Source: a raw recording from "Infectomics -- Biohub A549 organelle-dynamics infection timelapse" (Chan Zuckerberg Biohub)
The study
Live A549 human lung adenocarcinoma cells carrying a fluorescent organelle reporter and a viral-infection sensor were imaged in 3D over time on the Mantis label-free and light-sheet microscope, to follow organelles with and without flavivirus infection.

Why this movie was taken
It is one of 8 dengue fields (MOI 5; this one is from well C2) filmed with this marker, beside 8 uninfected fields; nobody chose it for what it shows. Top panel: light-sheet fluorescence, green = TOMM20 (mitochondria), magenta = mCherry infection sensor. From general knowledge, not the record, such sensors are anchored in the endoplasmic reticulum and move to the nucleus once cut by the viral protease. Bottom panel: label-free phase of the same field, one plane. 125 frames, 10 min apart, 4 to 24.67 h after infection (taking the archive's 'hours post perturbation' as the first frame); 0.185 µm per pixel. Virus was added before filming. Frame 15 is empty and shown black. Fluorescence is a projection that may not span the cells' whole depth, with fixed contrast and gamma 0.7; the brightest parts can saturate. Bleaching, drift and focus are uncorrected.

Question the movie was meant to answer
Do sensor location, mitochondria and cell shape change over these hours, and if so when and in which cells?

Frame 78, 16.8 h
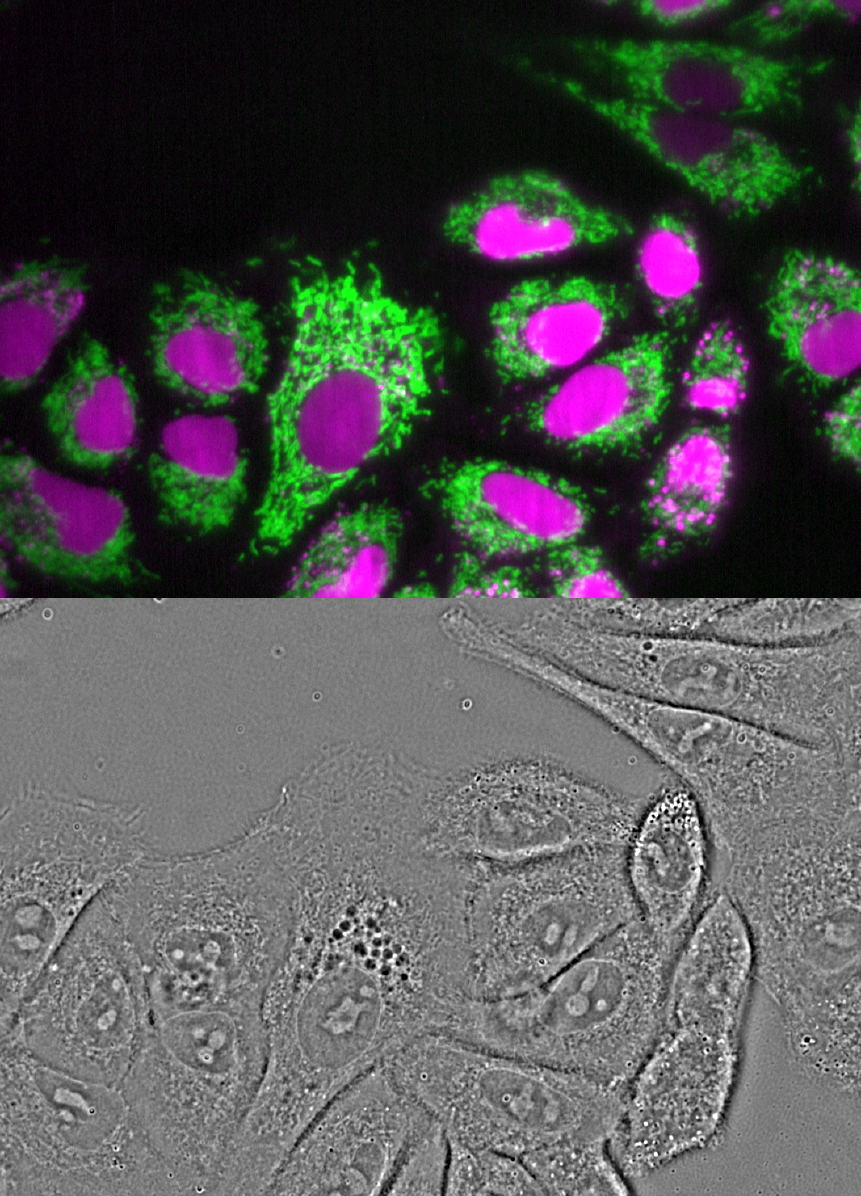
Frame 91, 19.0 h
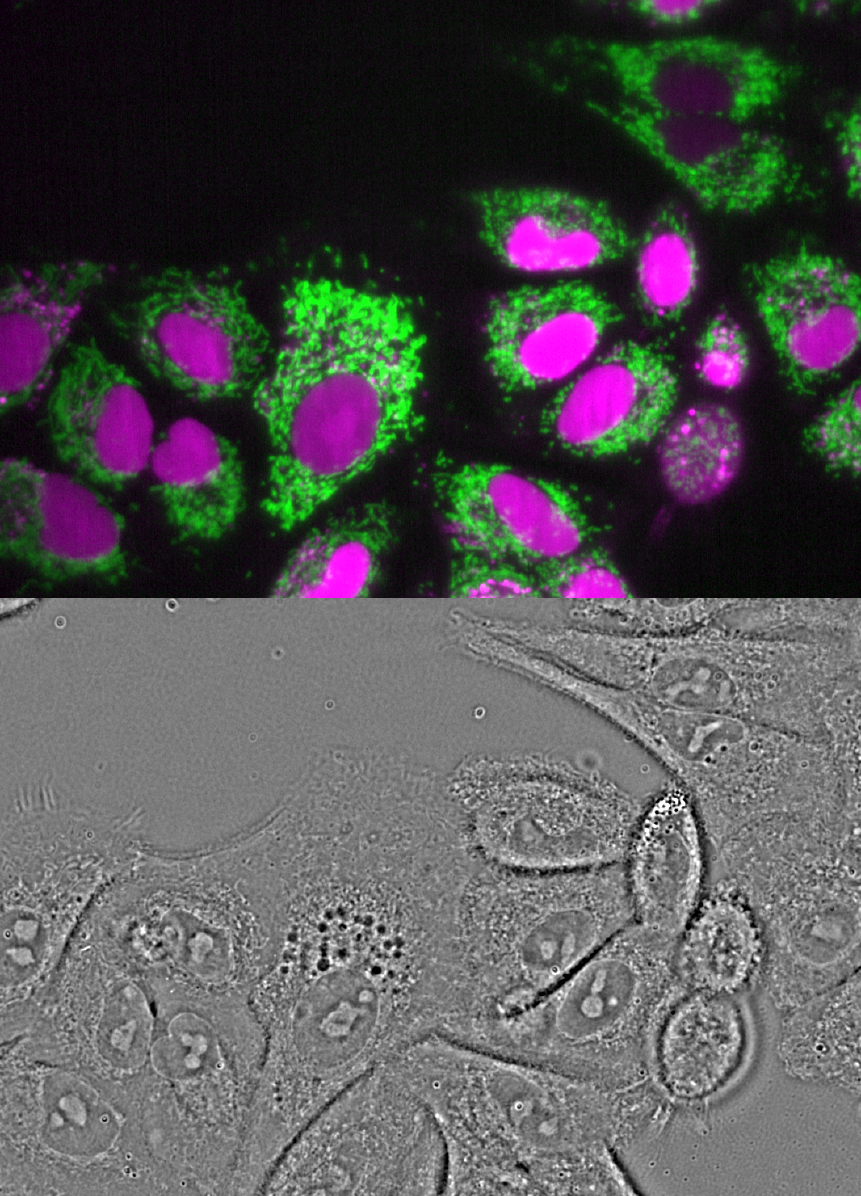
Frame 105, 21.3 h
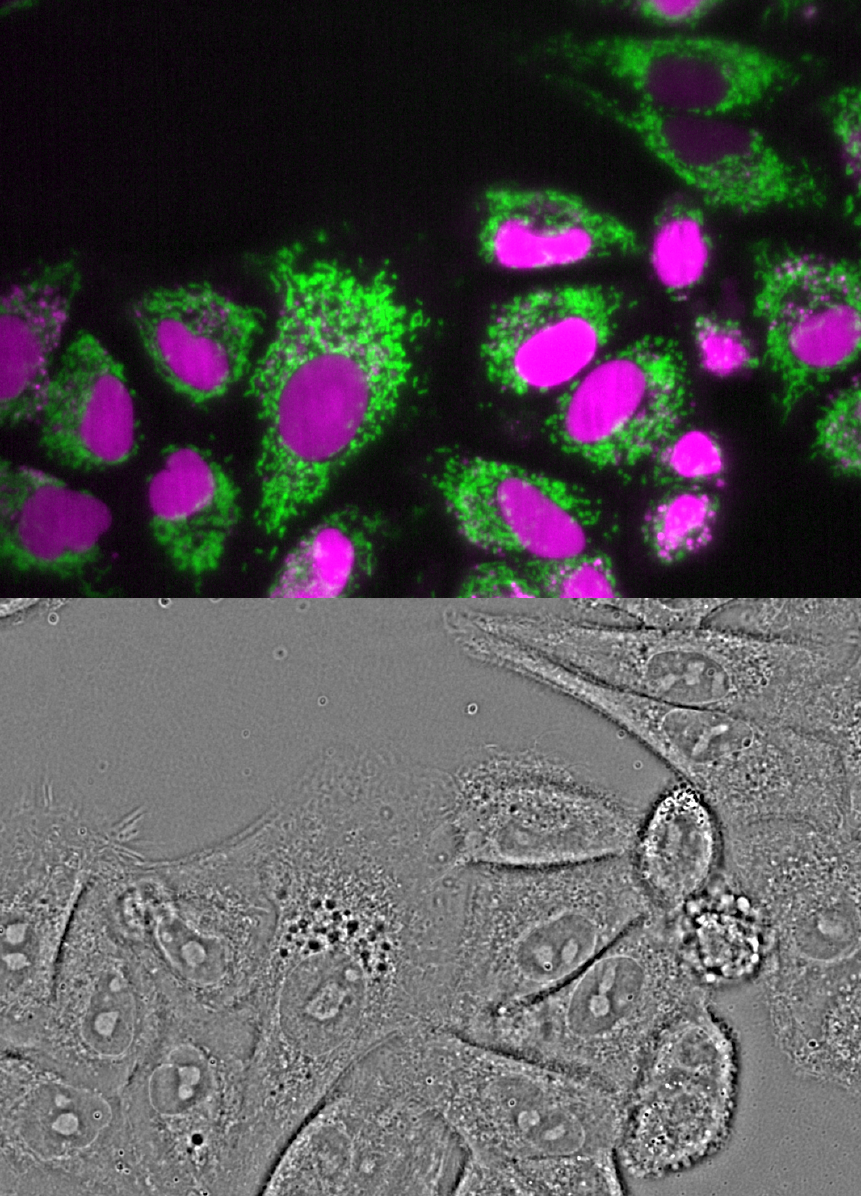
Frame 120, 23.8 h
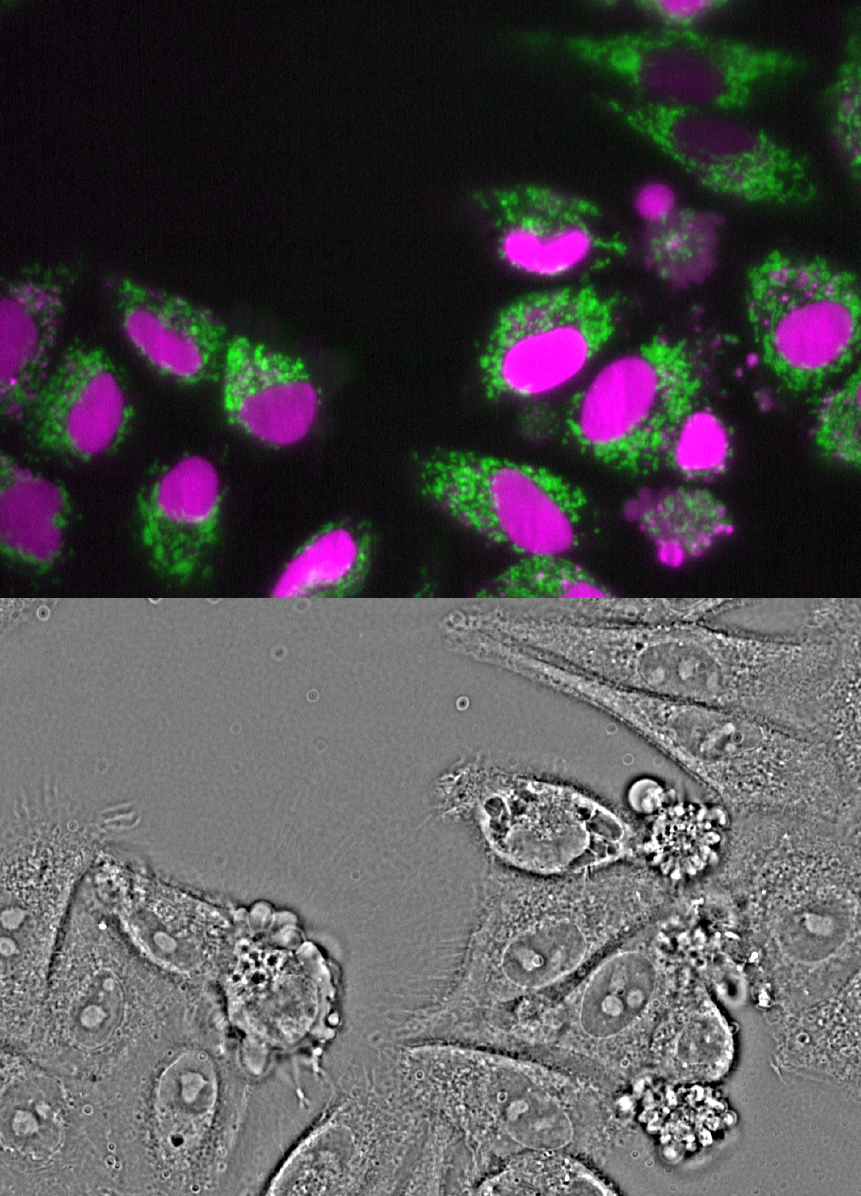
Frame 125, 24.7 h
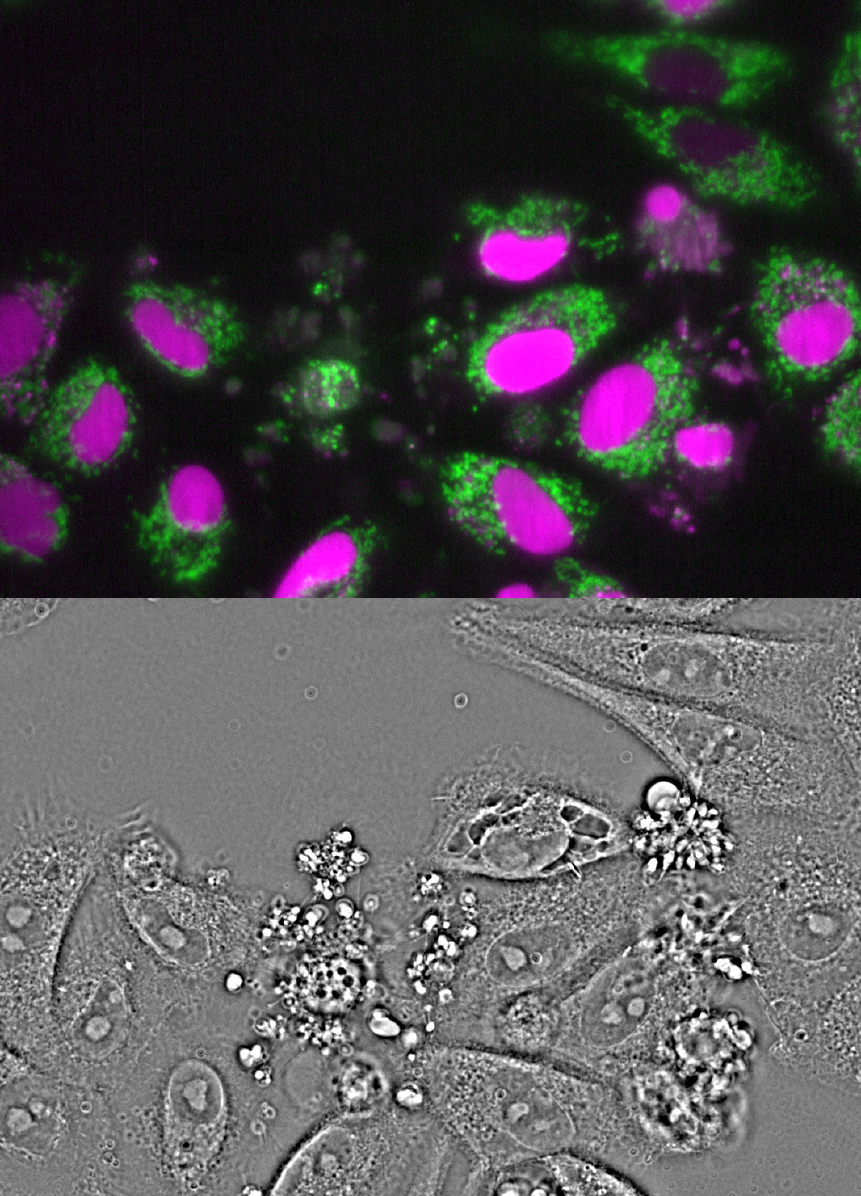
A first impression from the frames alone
Deaths follow the shared clock more than time since each cell divided. Seen: the compact lineage divided at two widely separated times (about 10.7 h and 19.8 h), yet all four descendants die or begin dying between about 21.3 and 24.7 h. The upper compact daughter, one late daughter and the non-touching high-TOMM20 cell collapse between about 23.3 and 23.8 h. Cells only about 4 h past mitosis die alongside cells about 13 h past it. Inference: time since infection, a diffusing death signal from the first dying neighbour, or a field-wide disturbance sets the moment better than time since division. A shared history of the compact lineage, such as a virus load inherited from one common mother, could also synchronise it but would not explain the high-TOMM20 cell.

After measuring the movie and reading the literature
Dengue deaths build up late, without clear bursts
In four films of dengue-infected lung cells, 28 deaths accumulated from about 16 to 25 hours, so two touching sister pairs born nine hours apart all dying within about three hours needs no special death signal, though why those four died while most neighbours lived is untested.

What could not be tested comes first: there is no death or virus-load marker, no blocking experiment, and I did not trace families in other fields. Causes below are inferred.

The reader's events are real. Two compact touching cells divide at very different times, one by 10.67 h and one by 19.5 h, and 4 of 4 daughters die between 21.3 and about 24.5 h. They bleb in phase, and sensor and mitochondrial signals disperse in fluorescence, so projection did not create the deaths. The high-TOMM20 cell collapses between 23.7 and 23.8 h. Two daughters die 4-5 h after mitosis and two after 11-13 h.

The proposed synchrony needs no special cause. I hand-scored 28 deaths in four dengue fields from two wells: 3, 3, 5 and 13 per two hours from 16 to 24 h, then 4 in the last 40 minutes. These counts are not corrected for growing cell number, and the last interval looks more like a plateau than a further rise. Given this pattern, three of six deaths within 30 minutes is unremarkable (P = 0.25-0.35). Deaths in one field are no closer in time than deaths in different fields (15 close pairs, 16.1 expected), though this would miss modest coordination. No shift or brightness jump was found. I saw no such deaths in two uninfected fields, where a similar compact quartet survived.

The contrast with time since division is weaker than it looks. The film ends 5.2 h after the second division, so late daughters seen to die must die young. Without any clock, equally tight clock times arise about 9% of the time. The late pair does show that no long fixed delay after mitosis is needed.

The clock does not explain who dies. Of about 18 other cells, 1-2 died, including the high-TOMM20 cell; cells with early, bright nuclear sensor did not collapse. Family or shared condition might therefore matter, but this is one family, chosen afterwards, whose cells touch, and whose common mother was never filmed. Contact remains a live alternative.

Relatives sharing fate is known: A549 sisters in a toxin (PMC6039982) and cisplatin-treated sisters and cousins (PMC6299096). Flavivirus apoptosis is well reviewed. I found no pedigree of death times under dengue, and the record has no paper. What is left is a hint from two sister pairs. Pedigrees across all eight dengue fields with death and virus-load markers would test it.

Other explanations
1. Diffusing or contact death signal: about 20%. For: the compact cells touch; two neighbours in field_C_2_001000 die at about f119 and f121. Against: no within-field excess of close pairs (15 vs 16.1); 2 h between the first compact death and the next; cells beside the debris survive; the high-TOMM20 cell does not touch them. Spatial clustering itself was not tested. 
2. Field-wide disturbance at 23.3-23.8 h: about 3%. For: 8 of 28 deaths fall in f117-120. Against: deaths build from 16 h; no shift or intensity jump; no deaths in 2 uninfected fields. Stage logs unavailable. 
3. Age since mitosis sets death: about 5%. Against: ages 3.8-13.0 h, and cells born near 6 h live beyond 18 h. Truncation weakens this (P = 0.09-0.11). 
4. Light damage alone: about 4%. Against: 2 uninfected fields filmed with the same layout and timing show none. Light added to infection is not excluded. 
5. Defective late mitosis killed the late pair: about 8%. For: they never spread after f94. Against: the early pair also stayed compact and lived 11-13 h.

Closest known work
Nearest opened: PMC6039982 (passages), A549 cells in yessotoxin; sisters tend to die by the same mode and pedigrees are more informative than independent cells. Same: cell line, lineage-linked death. Differs: toxin, and death mode rather than timing. 
PMC6299096 (opened, passages): cisplatin-treated HCT116; apoptosis times correlate in sisters (about 0.64) and cousins (about 0.38), and competing fates can bias observed times. Differs: drug, time from birth. 
PMC9640912 (opened, passages): dengue protease reporter in U2OS; nuclear entry from about 8 h, half-maximum about 14 h; no death or lineage timing in the passages read. 
PMC4697809 (opened, passages): dengue in A549 reporters; death not prominent in its low-MOI time course; no single-cell death times in the passages read. 
Abstracts only: PMC5618009, PMC8024479 (flavivirus apoptosis reviews); PMC7150866 (La Crosse virus, interferon-dependent bystander apoptosis). 
Left as new: only one hint, in two sister pairs, that relatives share death fate under dengue.

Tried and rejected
Automatic high-contrast phase area as a death counter: it also rises in an uninfected field (other6, about 2.5 to 10%) from round and compact cells, so it failed as a death measure and deaths were hand-scored, unblinded. 
Burst at 23.3-23.8 h and field disturbance: not supported. 
Sensor brightness as predictor: near 12 h, survivors 0.33-0.93 and dying cells 0.31 and 0.69; overlap, too few tracks, expression-confounded; no formal test. 
Limits: edge deaths uncertain by 1-3 frames and some may be missed; vacuolated but uncollapsed cells not counted; uninfected cells not counted and viewed at sampled frames. 
Not run: death per cell at risk, spatial clustering, pedigrees in other fields, registration between C2 fields for overlap. Folders other2 and other8 were on disk but not opened through the tool, so not used. 
Projection: blebbing is seen in the single-plane phase and dispersal in the separate fluorescence panel, so projection did not create the deaths. Rounding out of the imaged depth can change sensor brightness. The crop hides neighbours, and the film's end partly creates the clock-versus-age contrast.

